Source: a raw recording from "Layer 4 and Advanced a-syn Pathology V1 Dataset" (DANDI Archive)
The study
Alpha-synuclein preformed fibrils, which seed Lewy-like aggregates, were injected into mouse primary visual cortex (V1), and neuronal calcium was imaged there in vivo: in layer 4 at 3-6 months, and in another mouse line at an advanced stage of pathology. The files do not say whether a given mouse got fibrils or was a control.

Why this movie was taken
It is one of many runs collected to follow V1 activity after injection, not chosen for its content. It is a spontaneous activity run in live Scnn1a-Cre:GCaMP8s mouse 1461, 3 months after injection. Two-photon imaging shows GCaMP8s, a calcium indicator targeted mainly to layer 4 excitatory neurons; it brightens when they fire and does not label aggregates. Left: fluorescence at fixed contrast, gamma 0.8. Right: same field, dF/F above each pixel's 30th percentile in this clip, 0% (black) to +100% (white); fine speckle is noise, embossed edges are motion. The clip covers 0-59.6 s, 150 frames 0.4 s apart, each averaging 4 raw frames (2250-2849 of 3000, 10 Hz), so faster events are blurred. Frames were rigidly aligned and smoothed; bleaching was not corrected. Scale and depth are not recorded; orientation may be altered.

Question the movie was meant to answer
What spontaneous calcium activity, if any, occurs in this V1 field, and where and when?

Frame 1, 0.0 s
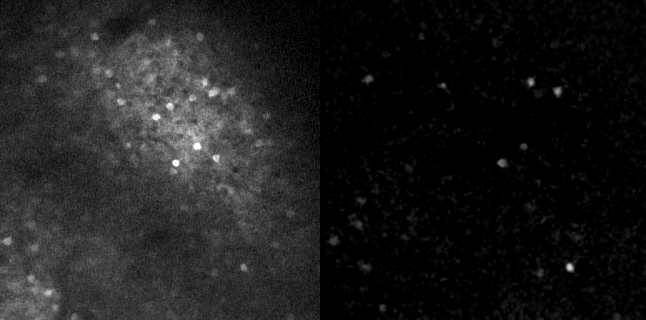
The tissue is primary visual cortex of a live mouse, and the labelled cells are mainly layer 4 excitatory neurons, which normally receive visual input from the thalamus and pass it to other cortical layers. When such a neuron fires, calcium enters through voltage-gated channels and binds GCaMP8s, so its soma brightens, then fades as calcium is pumped out. Here, small round somata sit in a haze of labelled neurites, concentrated in one large patch and part of a second at the field's corner. The sparse zone between them may reflect uneven expression or an imaging plane that leaves the labelled layer. The run asks which cells fire spontaneously, and whether singly or together; it cannot show aggregates or whether this mouse received fibrils.

At the start, activity is sparse. An isolated neuron in the sparse zone shows the strongest rise over its baseline, two near neighbours on one flank of the large patch are also raised, and a few others are weakly so. The patch's neuropil stays near baseline, arguing against a population-wide event at this moment. Some of the brightest somata show little or no rise, so their brightness probably reflects high indicator content or persistently raised calcium. A single frame cannot tell whether the raised cells are starting or ending their transients.

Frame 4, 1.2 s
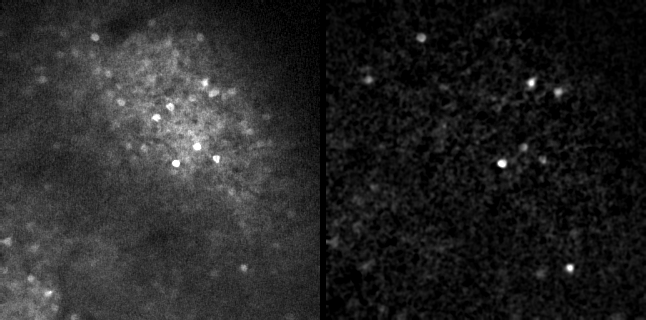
A few neurons fire while most labelled somata stay near baseline, and the active cells keep different time courses. The clearest is a soma on the large patch's inner edge, which climbs from a modest rise to near the top of the dF/F range by 0.8 s and stays there. In V1, GCaMP8s reaches half its single-spike response in under 5 ms (PMC10060165), so a climb this long probably reflects repeated spikes whose calcium signals add up. This cell was already among the brightest, so high resting fluorescence did not mean it was inactive.

Another soma, beside a dark, vessel-like gap at one end of the patch, rises more gradually, and one near the first cell becomes weakly raised by 0.4 s. The isolated neuron stays high. Both flank cells strengthen, one of them to nearly twice its starting rise, so at least that cell is still adding spikes faster than calcium is cleared.

A faint rise also spreads across the field, sparse zone included: perhaps weak neuropil activity, but a small focus shift could produce it.

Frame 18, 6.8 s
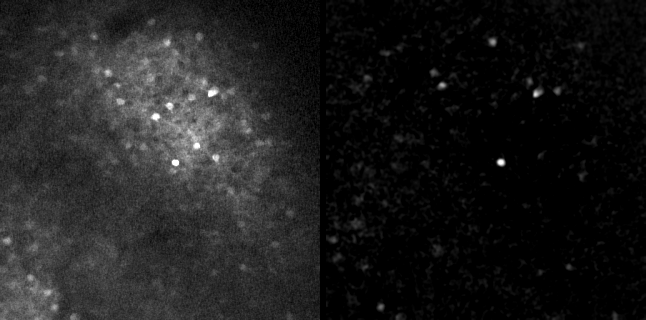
Activity passes from one small set of neurons to another, while one cell stays high throughout. The isolated neuron peaks at about 1.2 s, falls to little more than half that by 3.2 s and is close to baseline by 6.8 s. That is slow for GCaMP8s after a single spike, so its firing probably tapers off rather than stopping at once. The flank pair and the soma beside the vessel-like gap also fade, at different rates.

Meanwhile a third flank neuron, between the fading pair, becomes raised by 4.8 s, jumps to the top of the range at 5.6 s and has dimmed to about two-thirds by 6.8 s. A soma beside the corner patch peaks on its own at 4.8 s. By 6.0 s a soma near the patch's gap-side end and two neighbours on the opposite flank are also up, perhaps through shared input, though their overlap could be chance.

The inner-edge soma stays near the top of the range for over 5 s. Slow clearance alone is unlikely given the isolated cell's fall, so it probably keeps spiking; clipping hides individual bursts.

The faint field-wide rise fluctuates, then largely disappears over the patch by 6.8 s. Weakening neuropil activity or a focus shift could explain this.

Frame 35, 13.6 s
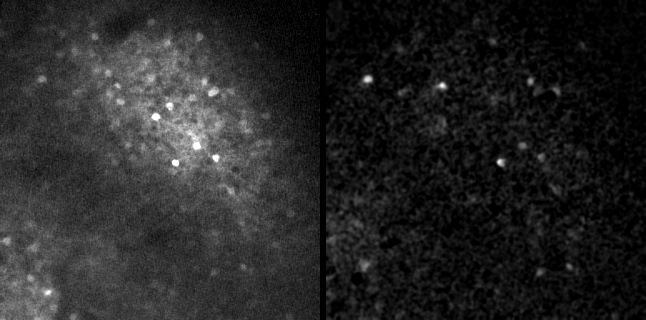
The inner-edge neuron's sustained firing probably subsides: its soma falls from near the top of the range to a weak rise by 9.2 s. GCaMP8s calcium signals from isolated spikes fade faster than this, so the decline probably reflects firing that thins out over a few seconds. Through 8.0-9.2 s the field-wide signal and most raised cells are also low, so a shared drop, perhaps in focus, may exaggerate this fall.

Other neurons then take over at staggered times. A soma well outside the patch, past the opposite flank, builds from 9.2 s to near the top of the range by 12.4 s, suggesting accumulating spikes. One of the first flank pair becomes active again around 10.8 s. Two somata near the inner-edge cell follow: one is up by 10.4-11.2 s, while its bright neighbour rises clearly only at 12.4 s and is already fading at 13.6 s, as a brief burst would.

At 13.6 s the inner-edge cell and one opposite-flank soma are high again, probably renewed firing. The simultaneous field-wide rise is less certain, because paired bright and dark edges indicate tissue motion.

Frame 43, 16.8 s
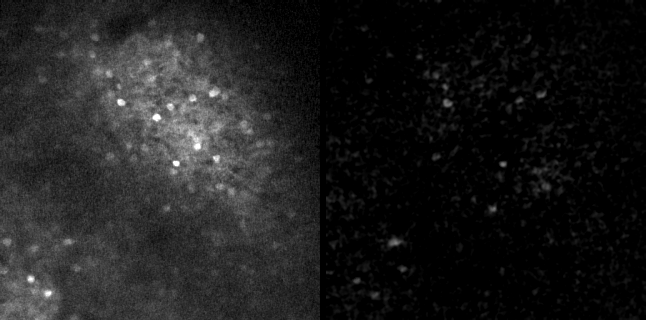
The imaged tissue changes around 15 s, so the turnover of active neurons here mixes real firing with a change of imaging plane. The resting pattern of somata and neuropil alters across both patches within about a second, without a matching sideways shift, and has not returned by 16.8 s. The cortex has probably moved along the optical axis, so some somata drop out of focus as others come in.

Before this, the inner-edge cell's renewed rise reaches the top of the range at 14.0 s, then falls to a modest level by 15.6 s. The climb precedes most of the change and is probably firing; its decline overlaps the shift. The soma outside the patch fades nearly to baseline by 16.4 s, and the raised opposite-flank soma holds until 14.8 s and then declines. Neither loss can be credited to silence alone, because both may have left the plane.

The same caution applies to the new cells: an opposite-flank neighbour raised at 14.8 s, a soma near the patch's end away from the gap that rises with its surrounding neuropil from 15.6 s, and sparse-zone and corner-patch-margin somata clear by 16.4 s. The neuropil-linked rise fades within about a second, which fits a brief local event, but the others may simply have entered focus.

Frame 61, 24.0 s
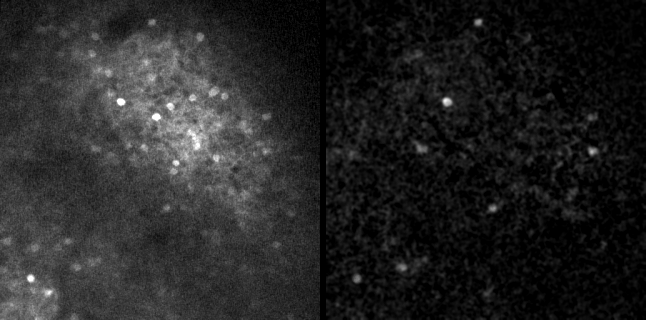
One neuron just beyond the large patch, at the end next to the vessel-like gap, now fires strongly. Its soma is near baseline at 16.8 s, at the top of the dF/F range by 18.0 s and still there at 20.4 s. It then fades to a weak rise by 22.8 s and strengthens again modestly by 24.0 s. Repeated spiking, a pause in which calcium is cleared, and a little renewed firing would explain this. Its surround stays dark at 18.0 s, so neither local neuropil nor a field-wide shift produced the onset.

Weaker rises elsewhere are harder to read. From about 18.8 to 20.8 s the resting tissue pattern drifts partly back toward its appearance before 15 s, and several somata, including a very bright one at the patch's centre, are modestly raised only in that window. They may have fired, or focus may have moved. A soma beside the inner-edge cell rises briefly at 20.4 s.

By 21.6 s a corner-patch neuron is up; it weakens with the field-wide lull at 22.0-22.8 s and recovers. From 23.2 s an opposite-flank soma climbs steeply and is high by 24.0 s, with weaker rises in scattered cells. The field-wide signal reappears at 24.0 s, so those weak rises may partly reflect neuropil or focus.

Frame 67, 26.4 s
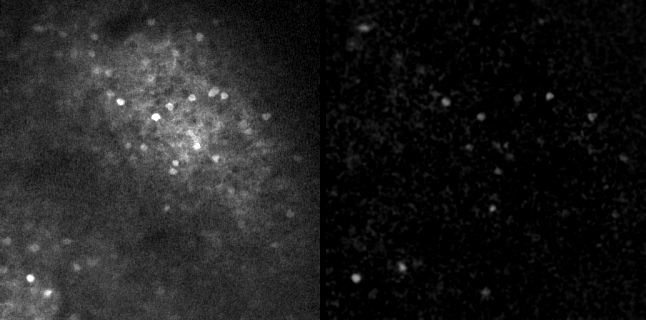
A very bright neuron near the large patch's centre fires a brief, strong burst that invades its processes. Its soma goes from near baseline at 24.0 s to the top of the dF/F range by 24.4 s, when short thin processes beside it also rise, probably dendrites where back-propagating spikes opened calcium channels. The processes fade by about 25.2 s and the soma is weak by 26.4 s. A fast rise and steady decay suggest one burst followed by calcium clearance, unlike the inner-edge cell's long plateau.

The nearby opposite-flank soma, already high at 24.0 s, holds until about 25.2 s, then also fades. Their overlap may reflect shared input, but one coincidence cannot show it.

The faint field-wide signal strengthens at 24.4 s and nearly vanishes by 26.0 s, perhaps exaggerating these declines. Against that fall, a far-edge soma emerges from 25.2 s and the corner-patch neuron stays strong, so their activity is probably local.

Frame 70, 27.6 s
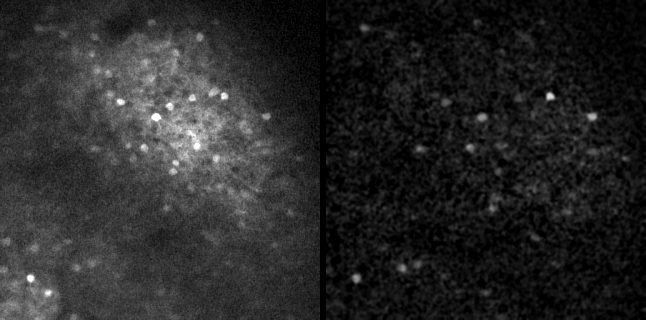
Several neurons around the large patch start or strengthen within about a second but follow different courses, which fits separate spike trains better than a single network event. The far-edge soma seen since 25.2 s keeps climbing and is strongest at 27.6 s, while a soma beyond the same margin strengthens by 27.2 s and stays up. Both probably add spikes faster than calcium is cleared. Another far-side soma jumps at 26.8 s but is weak again by 27.6 s, as a brief burst would be, and an inner-side soma peaks around 27.2 s. Their near-simultaneous rises at 26.8 s could reflect shared input or chance.

The very bright central soma stops decaying and holds a modest rise, perhaps with a few further spikes, while the opposite-flank soma continues to fade. By 27.6 s the faint field-wide signal returns, mottled toward the patch's end: weak neuropil activity or a focus shift. The brief cell falls against it, so its decline is probably real.

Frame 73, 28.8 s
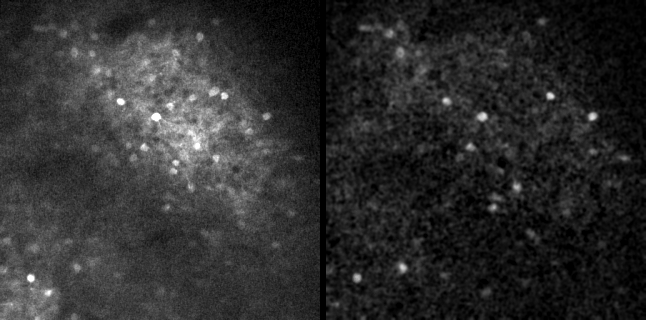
Two bright neighbouring neurons, one at the large patch's centre and one on its opposite flank, fire again or more strongly, slightly out of step. The very bright central soma dips at 28.0 s, then climbs to near the top of the dF/F range by 28.8 s. This is probably renewed spiking, without the clear rise in nearby processes seen in its earlier burst. The opposite-flank soma, which burst alongside it at 24.4 s, builds from 27.6 s and is nearly at its peak by 28.4 s, slightly ahead. Two overlapping episodes make shared input more plausible, though still unproven. Another soma on the patch's inner margin rises gradually from 28.0 s.

The far-edge soma, the one beyond that margin and two neurons in or near the corner patch stay raised, probably through continued firing, while a sparse-zone soma outside the inner flank fades by 28.4 s.

Near the patch's gap-side end, diffuse neuropil signal grows from 28.4 s, and at 28.8 s two somata join it, one ring-shaped, as expected when GCaMP8s is excluded from the nucleus. This may be local activity, but several somata elsewhere become indistinct, so a focus shift may have brought these cells into view.

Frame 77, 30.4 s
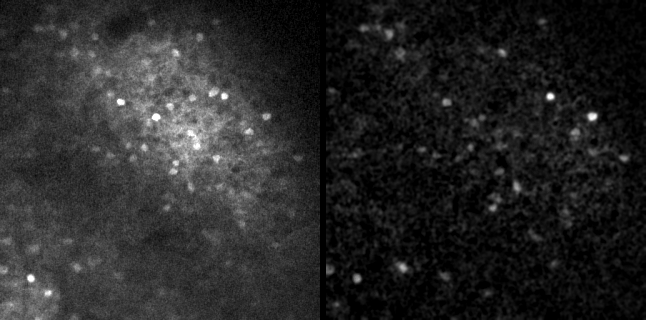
The inner-side neurons finish short bursts while two far-side neurons keep firing. The very bright central soma holds high until 29.2 s, then falls steadily to a weak rise by 30.4 s, probably calcium clearance after its second burst. The inner-margin soma peaks at 29.2 s, and its dimmer neighbour about 0.4 s later. Both drop sharply by 30.0 s, perhaps after shared input, though they also sit close enough for a small focus change to affect both.

In contrast, the far-edge soma and the one beyond that margin stay near the top of the range as the field-wide signal fades, so their sustained firing is probably local. A soma between them and the patch's far-side interior rises briefly, strongest at 29.6 s. Another, high on the patch, rises at 29.2 s and remains up.

The ring-shaped soma and surrounding neuropil weaken together, which fits either ending local activity or focus moving away.

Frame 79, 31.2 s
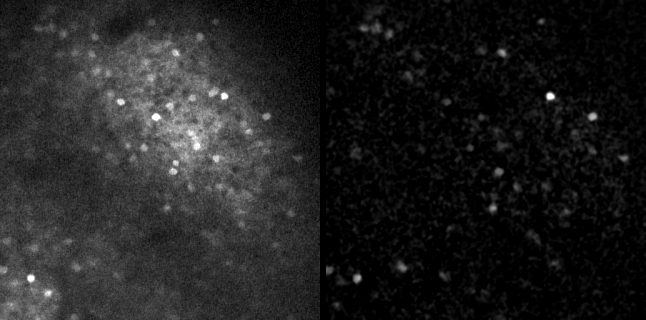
A lull sets in: most weakly raised neurons sink toward baseline, while a few keep or regain calcium. The far-edge soma stays at the top of the dF/F range, now for several seconds, so it probably keeps spiking. Its partner beyond that margin holds until 30.8 s, then drops by more than a quarter within one frame, at 31.2 s. They had shared a long raised period, but this split suggests their firing is not tightly locked.

The soma between them and the interior fades, as do an opposite-flank soma and one just off the inner flank, consistent with calcium clearance. The faint field-wide signal also weakens, so a focus shift may add to these losses.

Against that fall, a soma on the patch's inner side strengthens modestly through 31.2 s, and one farther into the sparse zone recovers after a slight dip, perhaps from a few new spikes. A corner-patch neuron and the soma high on the patch stay raised. No population-wide event appears.

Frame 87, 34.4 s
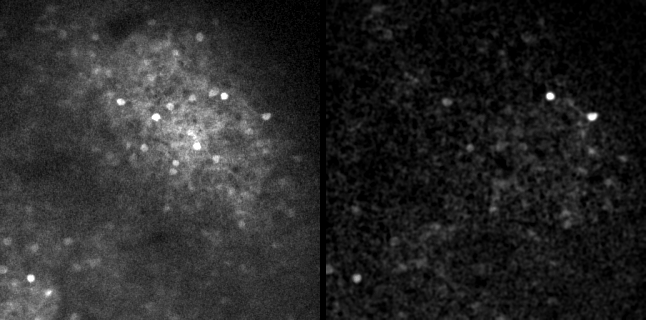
The neuron beyond the large patch's far margin fires a new burst on top of its long raised period. Its soma weakens to about half of the range by 33.2-34.0 s, then jumps to the top at 34.4 s. Faint thin processes beside it also rise, probably dendrites where back-propagating spikes admitted calcium. Apart from a small dip at 33.2 s, when the whole field dims, the far-edge soma stays at the top, so it probably keeps spiking, though clipping hides any burst shared with its partner.

Elsewhere, activity mostly winds down. The inner-side soma fades over several frames and the soma high on the patch is near baseline by 34.0 s, which fits calcium clearance. The sparse-zone soma off the inner flank dips by 33.6 s but recovers at 34.0 s. A corner-patch neuron stays raised while a sparse-zone neighbour fades.

The weak field-wide signal comes and goes, low at 33.2 s and broad at 34.4 s, reaching the sparse zone. Weak neuropil activity is possible, and in V1 such activity is coherent over at least 200 micrometres in layer 2/3 (PMC5519560). Several somata become indistinct then, however, so a focus shift may contribute and exaggerate some losses.

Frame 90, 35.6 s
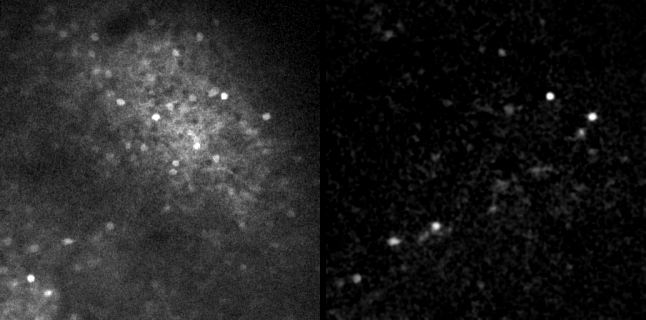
Two sparse-zone neurons between the large and corner patches become active together, while the far-side pair stays high. Both are clearly raised by 34.8 s, strengthen by 35.2 s and hold through 35.6 s, with diffuse signal beside the one nearer the large patch, perhaps from its processes or local neuropil. Shared input could explain the common onset, but one coincidence cannot show it. Their rise continues as the field-wide signal falls, which favours local firing, although dim somata sharpening elsewhere mean a focus shift may contribute.

Beside the far-margin soma, a compact spot rises at 34.8 s, peaks around 35.2 s and weakens slightly. It is probably a neighbouring soma, but a faint link to the bursting cell means it could be a dendrite. That cell's other thin processes fade while its soma stays near the top of the range, as does the far-edge soma. The long-raised corner-patch neuron begins to decline, consistent with slowed firing and calcium clearance.

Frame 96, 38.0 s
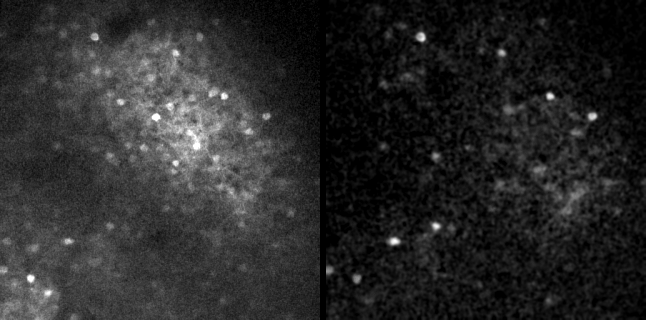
The far-side pair's long firing episode falters and then resumes. The far-edge soma drops below the top of the dF/F range by 36.4 s, stays lower through 37.2 s and recovers at 37.6 s. Its far-margin partner dips almost as far at 36.8 s, while the compact spot beside that cell fades. The field-wide signal is at its lowest then, so a focus shift may deepen both dips. Still, the two sparse-zone neurons do not dip with them, and the far-edge soma remains low after the field-wide signal returns, so a real slowing of spikes is likely, perhaps with shared input.

The sparse-zone neurons stay high together but differ in course: the one nearer the corner patch keeps climbing to match its partner by 37.6 s. They may share input, but their spike trains are not identical. The soma high on the patch peaks briefly at 37.2 s. At 38.0 s the neuron beside the vessel-like gap jumps from near baseline, probably a fresh burst.

From 37.6 s a diffuse, branching neuropil signal grows near the patch's end, stronger than its surroundings. Local dendritic or axonal activity is plausible, though focus may contribute.

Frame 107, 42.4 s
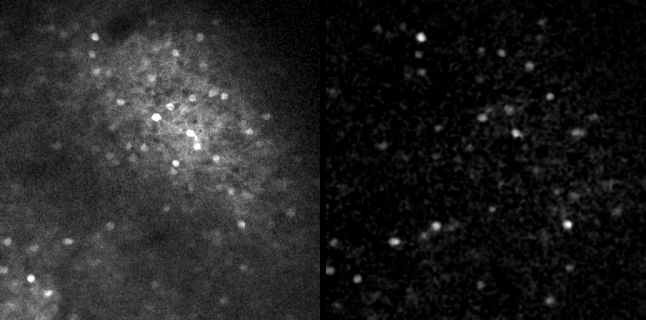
Firing passes from the far-side pair to other neurons. The far-margin soma fades mostly by 39.6 s and the far-edge one more slowly, to about half by 42.4 s, as spikes slow and calcium clears. The neuron beside the vessel-like gap stays high, so its 38.0 s rise began sustained firing; two neighbours join by 40.0 s. The soma beside the corner patch, last clearly active near 5 s, fires a strong burst: it is up at 39.6 s, at the top of the dF/F range by 40.0 s and down to a weak rise by 42.4 s.

The branching neuropil signal near the patch's end fades after 38.8 s, leaving two raised somata. A second diffuse patch, beside the still-raised sparse-zone pair, peaks around 39-40 s and then weakens. Both are confined, favouring local neurite activity.

At 41.2-41.6 s several large-patch neurons rise together, making this the broadest overlap so far. A very bright soma, briefly up at 40.0 s, brightens again with a thin process, probably a dendrite, but has lost more than half of that rise by 42.4 s; a second bright soma and one beyond the patch's end stay up. Shared input is possible, though stronger field-wide signal then suggests focus may contribute.

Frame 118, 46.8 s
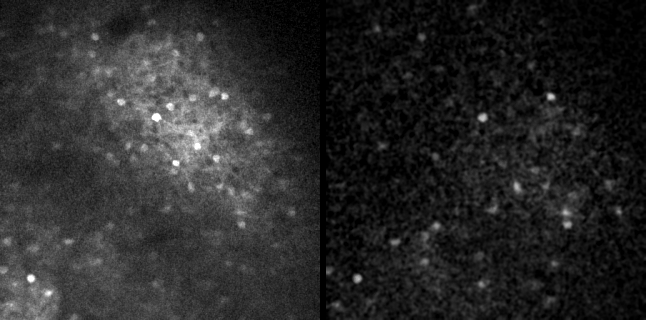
The large patch's bright neurons again fire in brief, separate bursts. The second bright soma, up at 42.4 s, fades to a weak rise by 44.0 s. A very bright soma nearby then jumps from a weak rise at 45.2-45.6 s to near the top of the dF/F range at 46.0 s. A thin process leaving it rises too, probably a dendrite invaded by back-propagating spikes. By 46.8 s the process has faded and the soma is dimmer as calcium clears.

Beyond the patch's end, the active soma peaks again at 44.0 s as an adjacent neuron becomes clearly raised. The first then declines while its neighbour holds, so shared input is possible but their firing is not locked.

The neuron beside the vessel-like gap fades, ending its long episode. The sparse-zone pair subsides only partway: the member nearer the large patch is still at about half of the range at 46.8 s, so it may keep firing at a lower rate. The corner-patch neuron strengthens from 45.2 s, and a far-edge soma by 46.8 s. The field-wide signal nearly vanishes at 44.8 s and is broad at 46.8 s, so a new elongated inner-flank spot then may be firing or a focus change.

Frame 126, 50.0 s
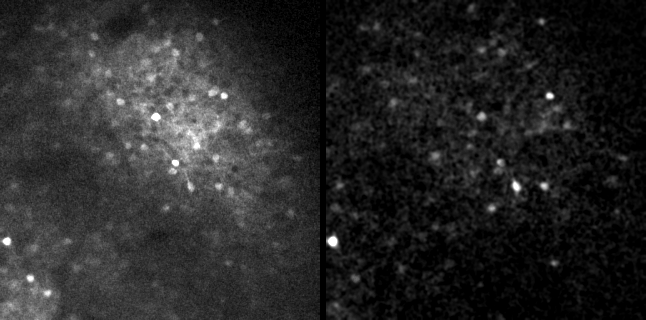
Firing moves to other single neurons, the strongest beside the corner patch. The soma that burst there at 40.0 s is weakly raised at 48.0 s, clearly up by 48.4 s, at the top of the dF/F range by 48.8 s and stays there, probably through repeated spiking.

The elongated inner-flank spot dims around 47.6-48.0 s, then jumps to the top of the range by 49.2 s, with a thin process visible leaving it. This shape and the steep rise suggest a neuron firing. Focus cannot be dismissed, because the fine pattern of the resting tissue changes around 47 s, but the field-wide signal is then below its 47.2 s peak. One flank neighbour builds from 47.2 s and stays up, while another peaks around 48.4 s with a sparse-zone soma before both fade. Shared input is possible, but their time courses differ.

The far-edge soma dips at 47.2 s, then holds high from 48.0 s, as renewed firing would. The corner-patch neuron and the pair beyond the patch's end subside, while the very bright soma that burst at 46.0 s keeps a moderate rise.

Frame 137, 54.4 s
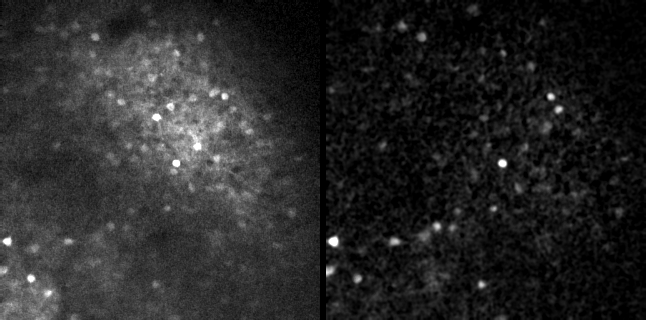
A very bright neuron on the large patch's inner edge, the early long-plateau cell, fires a new burst. Its soma is only modestly raised until 53.2 s, strengthens by 53.6 s and reaches the top of the dF/F range by 54.4 s. The nearby elongated neuron follows the opposite course, holding until 52.8 s and then falling to a weaker rise as calcium clears. One of its flank neighbours fades too; the other dips at 53.2 s and then recovers. Inner-edge firing therefore shifts between cells.

At the far edge, the raised soma dips from 50.4 s, then recovers by 52.8-53.6 s, while a close neighbour rises by 51.2 s, dips at 52.8 s and recovers. Shared input is possible, but their peaks are offset.

The two sparse-zone neurons between the patches become clear by 53.2 s, the earlier pair raised together again; diffuse signal between them may be neurites. They persist as the field-wide signal, broad at 52.8 s, falls, which favours local activity. The soma beside the corner patch stays near the top throughout, probably through continued spiking.

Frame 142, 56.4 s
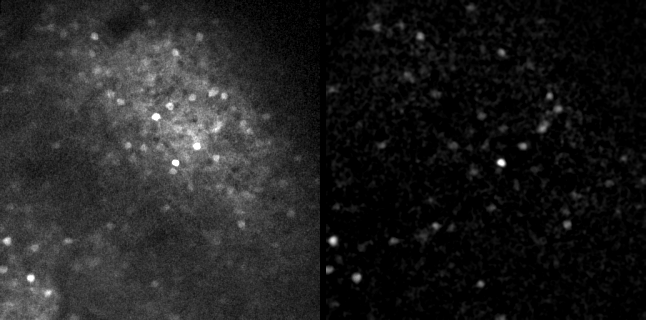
The inner-edge neuron's burst becomes another plateau, while a very bright neighbour fires a brief burst beside it. The inner-edge soma stays at the top of the dF/F range through 56.4 s, so it probably keeps spiking. The neighbour is up by 54.8 s, peaks around 55.2 s and fades to a modest rise by 56.4 s, as one short burst followed by calcium clearance would. An elongated spot between it and the far-edge pair rises with it, joined briefly by faint, thin signal. This could be an invaded dendrite or a second neuron; its slower fade leaves both open.

The far-edge pair dims from 55.6 s and the sparse-zone pair weakens earlier, probably as firing slows. The field-wide signal also collapses by 56.4 s, so a focus shift may exaggerate these losses. Against that fall, a soma near the patch's end, clear by 55.6 s, and one high on the patch, clear by 56.0 s, stay up, favouring local activity.

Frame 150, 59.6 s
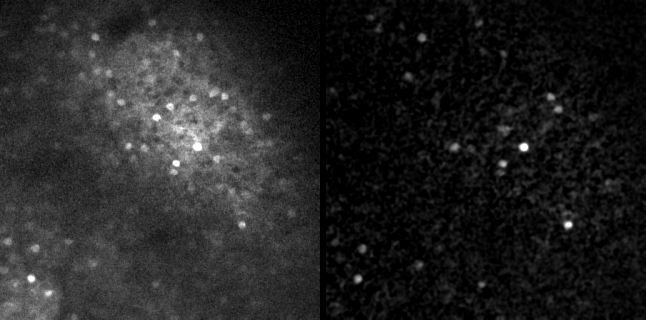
Firing shifts between two very bright neighbours on the large patch. The inner-edge neuron holds until 56.8 s, then declines to a moderate rise by 59.2 s, probably as its spiking slows and calcium clears. Its neighbour starts again at 56.8 s, reaches the top of the dF/F range by 57.6 s and stays there, so this second episode is probably sustained firing. The elongated spot near the far-edge pair fades as the neighbour climbs, which favours a separate neuron over its dendrite.

The soma near the patch's end jumps by 57.6 s and stays high, probably through added spikes. Beside the corner patch, the long-active soma fades to a weak rise by 59.6 s, while a nearby soma rises around 58.0 s.

The field-wide signal fluctuates, but these opposite changes cannot all come from one focus shift. The clip ends as it began: scattered neurons fire in overlapping, mostly staggered episodes, without a clear population-wide event.

